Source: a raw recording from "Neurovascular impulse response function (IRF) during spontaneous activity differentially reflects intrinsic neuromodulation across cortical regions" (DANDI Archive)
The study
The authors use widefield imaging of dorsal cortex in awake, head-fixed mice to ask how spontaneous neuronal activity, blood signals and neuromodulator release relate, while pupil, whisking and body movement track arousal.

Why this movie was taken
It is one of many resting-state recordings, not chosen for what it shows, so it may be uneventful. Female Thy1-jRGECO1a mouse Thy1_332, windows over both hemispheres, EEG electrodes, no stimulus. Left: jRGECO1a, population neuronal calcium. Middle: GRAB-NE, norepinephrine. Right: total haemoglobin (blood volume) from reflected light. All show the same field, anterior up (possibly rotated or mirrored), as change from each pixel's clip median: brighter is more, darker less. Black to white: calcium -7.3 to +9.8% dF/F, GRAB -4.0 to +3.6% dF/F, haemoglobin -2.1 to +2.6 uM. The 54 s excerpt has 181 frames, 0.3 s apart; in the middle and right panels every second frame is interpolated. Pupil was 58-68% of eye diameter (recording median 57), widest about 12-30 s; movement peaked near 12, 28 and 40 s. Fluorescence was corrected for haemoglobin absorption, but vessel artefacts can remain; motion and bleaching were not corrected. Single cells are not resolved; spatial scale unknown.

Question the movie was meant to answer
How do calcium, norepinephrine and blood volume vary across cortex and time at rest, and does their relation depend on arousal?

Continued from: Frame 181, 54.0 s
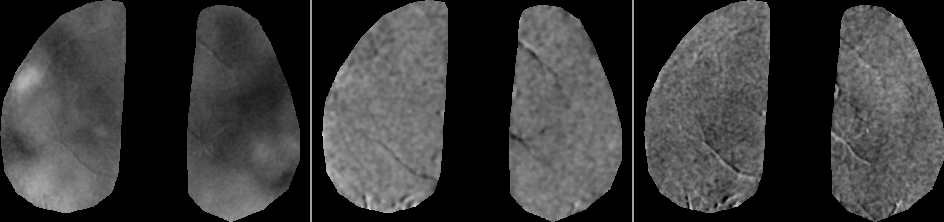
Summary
Awake cortex alternates between active and quiet states, and its vessels follow both local neuronal demand and a broader influence. Medial neurons of both hemispheres fired together around movement peaks (12.6, 29.4, 40.5 s), again as movement rose at 50-52 s, and in smaller bursts at 15.0, 16.2 and 33.0 s. Over the clip, medial calcium rose and fell with body movement (r about 0.87 in 2 s averages). Arterioles over that territory often dilated about 1-1.5 s later (13.8-14.4, 29.4-31.8, 42.0, 52.2 s), then emptied within one to two seconds, sometimes below baseline (18.6-19.2, 44.4 s). Branches converging on the midline sometimes filled later, as veins would. When medial bursts ended, activity often moved to lateral or anterolateral foci (19.2-21.9, 34.5, 44.4, 54.0 s).

Blood volume also rose and fell across both hemispheres without matching neurons. Six cortex-wide neuronal silences (1.5, 9.3, 19.8, 36.0, 44.7, 48.9 s) were each accompanied or followed within about a second by a fall in GRAB-NE and followed by a rise in blood, so blood surged while neurons were quiet. Waning norepinephrine releasing constricted arterioles would produce this order, but systemic changes could too. Dark arterioles in GRAB-NE show residual absorption, and motion also contributes.

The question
Partly. Calcium varies as shifting, often bilateral patches; GRAB-NE is nearly uniform; blood volume combines wide swings with dilation concentrated in medial-posterior arterioles. Across the whole cortex, blood volume does not follow calcium reliably. Locally it does: the medial-minus-lateral calcium difference predicts the same difference in blood 0.9-1.2 s later (r about 0.73), and the left-right difference in lateral cortex does so less strongly (r about 0.51). The clearest single cases are 12.6-14.4, 40.5-42.3 and 51.0-52.2 s, and even the 26.4 s posterior burst was followed by a brief local filling. Wide blood changes dominate or oppose calcium at 20.4, 36.3-40.2 and 48.6-49.8 s. GRAB-NE usually opposes blood (r about -0.44), but stays raised as some dilations begin or continue (31.2, 41.4 s).

Arousal dependence is unresolved. The strong local responses came with movement, but movement also brought the strong neuronal bursts, so this may be stronger drive, not changed coupling. The pupil never fell below the recording median, so low arousal was not sampled. In another recording of the same mouse, still and with a smaller pupil, GRAB-NE opposed blood more strongly (r about -0.77) and the medial-lateral coupling looked weaker (about 0.43); one pair of clips cannot establish a rule. GRAB-NE artefacts further limit the norepinephrine answer. Absorption left at arterioles (about -0.4% per uM) is too small to explain the 2-3% falls within 0.6 s, yet these seem too fast for clearance, and a mutant sensor in another mouse also showed whole-field steps of about 1.5%.

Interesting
1. Medial arterioles filled strongly while local neurons were quiet (20.4, 49.8 s), after a cortex-wide silence and as GRAB-NE fell. This could reflect release from constriction, a systemic pulse, breathing pulses blurred by the 0.6 s sampling, or neurons that jRGECO1a does not report. The sequence is fairly certain, its cause is not. Test with blood pressure and respiration recordings, adrenergic blockade, interneuron calcium imaging and a mutant-sensor control in the same mice.

2. Filling began near the midline before more lateral branches in one hemisphere at 12.6-13.2 s. Dilation may be conducted upstream along endothelium. Confidence is low, because the other hemisphere and the 42.0 s dilation filled along their whole length together, and flow direction is unknown. Test with faster two-photon diameter and flow imaging, focal stimulation and disruption of endothelial conduction.

3. Medial bursts often gave way to medial silence and lateral activity (19.2, 34.5, 44.4, 54.0 s). Competing cortical networks or a shift from trunk and limb to face processing could explain it. The pattern is moderately certain, its meaning speculative. Test by aligning full recordings to whisking and body movement, mapping areas, and silencing medial cortex or its thalamic input.

